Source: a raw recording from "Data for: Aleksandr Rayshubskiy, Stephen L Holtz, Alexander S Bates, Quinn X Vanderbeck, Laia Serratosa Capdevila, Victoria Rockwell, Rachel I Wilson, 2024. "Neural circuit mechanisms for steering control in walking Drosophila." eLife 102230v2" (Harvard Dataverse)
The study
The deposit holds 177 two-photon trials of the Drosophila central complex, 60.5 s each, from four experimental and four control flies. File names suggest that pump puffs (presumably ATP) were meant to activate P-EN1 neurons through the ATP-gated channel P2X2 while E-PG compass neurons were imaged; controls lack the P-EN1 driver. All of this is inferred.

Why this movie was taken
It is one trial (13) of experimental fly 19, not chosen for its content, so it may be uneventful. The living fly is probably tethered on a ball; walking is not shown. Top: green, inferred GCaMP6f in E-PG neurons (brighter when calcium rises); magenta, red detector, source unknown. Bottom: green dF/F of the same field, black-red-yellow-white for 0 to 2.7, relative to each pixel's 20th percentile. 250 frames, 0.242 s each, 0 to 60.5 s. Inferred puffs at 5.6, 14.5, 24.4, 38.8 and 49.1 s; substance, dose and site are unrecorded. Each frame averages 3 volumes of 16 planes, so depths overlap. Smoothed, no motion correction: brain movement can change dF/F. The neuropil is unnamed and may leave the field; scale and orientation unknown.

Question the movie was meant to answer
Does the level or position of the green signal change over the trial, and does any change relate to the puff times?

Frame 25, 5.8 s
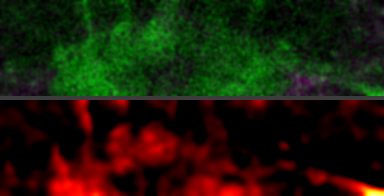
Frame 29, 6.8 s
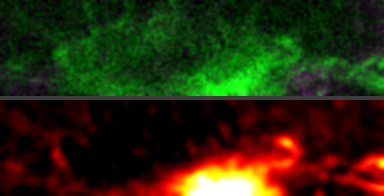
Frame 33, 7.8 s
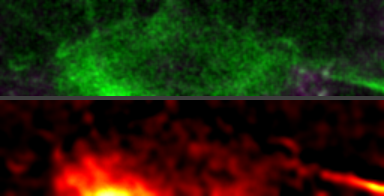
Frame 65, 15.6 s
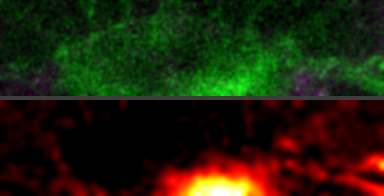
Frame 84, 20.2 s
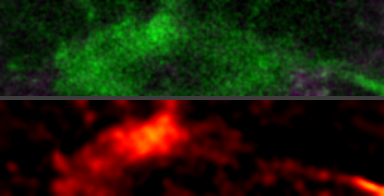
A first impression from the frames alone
The bump is weak or falling before every puff, and puff intervals are irregular. Frames: before puff 1 the bump had just collapsed (5.3 s). Before puff 2 only weak patches remained (13.6 s). Before puff 3 it had dropped and only partly recovered (23.5 to 24.3 s). Before puffs 4 and 5 a faint remnant was left (38.6, 48.6 s). The inferred puff intervals are 8.9, 9.9, 14.4 and 10.3 s. Inference: puffs may have been triggered by hand or by behaviour, perhaps when the fly was quiet. If so, a strong rise afterwards is partly expected from recovery, and a comparison with random times is too lenient. A low-amplitude bump may also be easier to capture with new input. Chance is possible with five events.

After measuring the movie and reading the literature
Compass activity dim before most hand-timed puffs
In one fly recording the brain's compass signal was dim before four of five chemical puffs and falling before all five, but three other recordings repeat this only weakly; the paper says the puffs were timed by hand, and why the signal was dim remains untested.

The E-PG neurons of the fly carry a bump of activity that marks heading. In this experiment brief puffs, ATP according to the paper, excite P-EN1 neurons and throw the bump to a nearly fixed place. The first reader saw a weak or falling bump before every puff, irregular intervals, and suspected that puffs were state-triggered.

What is seen: the bump was weak before 4 of 5 puffs and falling before 5 of 5 in this movie. Puff 1 came while the bump was still strong, and puff 3 after partial recovery. Falling is ordinary, 58% of puff-free frames, and 5 of 5 occurs in 8% of circular shifts. The level tests range from p=0.004 to 0.37 by null and window. Registration and removing the cut-off bottom sectors leave the result, so neither sideways motion nor the cut edge made it. Each frame averages three volumes and sixteen overlapping planes, and the ring is incomplete; a bump moving in depth or out of view could still look dim.

Does it repeat? Outside this movie, 9 of 13 experimental puffs were below the median (8 of 13 against puff-free frames), and the control trial gave 6 (8) of 13. The rank test on those 13 gives p=0.022 with all times but 0.113 once post-puff frames are skipped. Falling before every puff repeats in 0 of 3. The claim therefore covers this movie, not the dataset.

What causes it is untested. The paper states that each injection was timed by hand to maximise the jump. That accounts for irregular intervals and confirms the reader's guess of hand triggering. My first idea, that choosing moments when the bump is away from its landing place makes it dim, came out against: distance before puffs is ordinary (rank 0.46, n=18, p=0.70) and main-movie dimness survives without the landing sectors. A selected chance run, perhaps plus a small tendency to press at dim moments, is the remaining best account. Quiet behaviour cannot be tested without walking.

The reader's worry that the rise is mere recovery is not borne out: in 17 of 18 experimental puffs the peak exceeded every puff-free moment of its movie, against 1 of 12 in a control trial. The warning about lenient nulls is right for the pre-puff level. Easier capture of a weak bump is not supported by peak size (rho 0.0 to 0.8), on few events.

Nearest known: the source paper, which states the hand timing and discards faded-bump trials. Left over is an unproven bias towards dim moments, testable on the 177 trials with walking.

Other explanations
1. By-product of the jump-size rule: landing zone used consistently (modal sector in 15 of 18 puffs), but distance and sector-removal tests in the main movie came out against. In favour: excluding landing sectors weakens the pooled result to p=0.105, and in fly17 the landing sector itself was unusually dim (p<0.001). About 15%.
2. Puffs given when the fly was quiet. E-PG amplitude varies with turning speed (PMC5440168). Needs walking data: cannot be run. About 15%.
3. A deliberate rule to puff when the bump is dim: not stated; the paper instead discards faded trials. About 10%.
4. Post-puff frames inflate the null: confirmed contributor outside the main movie (p 0.022 to 0.113), little in main ranks (0.18 to 0.20).
5. Motion or the cut lower ring: tested, does not remove the main result. Focus change and depth overlap cannot be excluded.
6. Post-puff rise is only recovery from a low state: against; peaks exceed every puff-free moment in 17 of 18 experimental puffs, and in 1 of 12 control puffs. The one failure is fly19 t02 puff 1 (1.84 vs 2.07).
7. A dim bump is easier to capture: not supported; pre-puff level versus peak rho 0.7, 0.0, 0.2, 0.8, only 4-5 events each. Peak size is not the same as capture, so not excluded.

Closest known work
Nearest: PMC12279373 (opened, source paper). Same: hand-timed puffs and removal of faded-bump trials. Left as new: only the possible tendency for puffs to follow a dim bump, which is not established.
PMC5440168 (opened, passages): E-PG amplitude varies with rotational velocity; no puff timing in the passages read.
PMC12321575 (opened, passages): EPG bump width and amplitude vary with cue intensity; no P-EN1 puffs in the passages read.
PMC10881393 (opened, passages): selects trials by PVA amplitude above 0.3; different stimulus.
Green et al. 2019, the cited puff procedure: not found by search, not read.

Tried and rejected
Tried: brightest sector, PVA, whole-ring mean, landing-only and non-landing sectors; 0.5, 1 and 1.9 s windows; interval-matched and circular-shift nulls; slopes; registration; sector removal; distance from landing zone. Results against a general dimming: PVA pooled p=0.20 and non-landing p=0.105; non-landing circular shift p=0.22; slope pooled p=0.22-0.32; main whole-ring mean p=0.16-0.26. Results for it: all-sector pooled p=0.001-0.019, ring pooled p=0.008-0.035. None corrected for multiple testing. Could not run: walking, all 177 trials, focus change, full-ring measurement. Withdrawn from my first report: the by-product explanation as the leading one, and the remark that the lenient-null warning changes little; outside the main movie it changes p from 0.022 to 0.113.

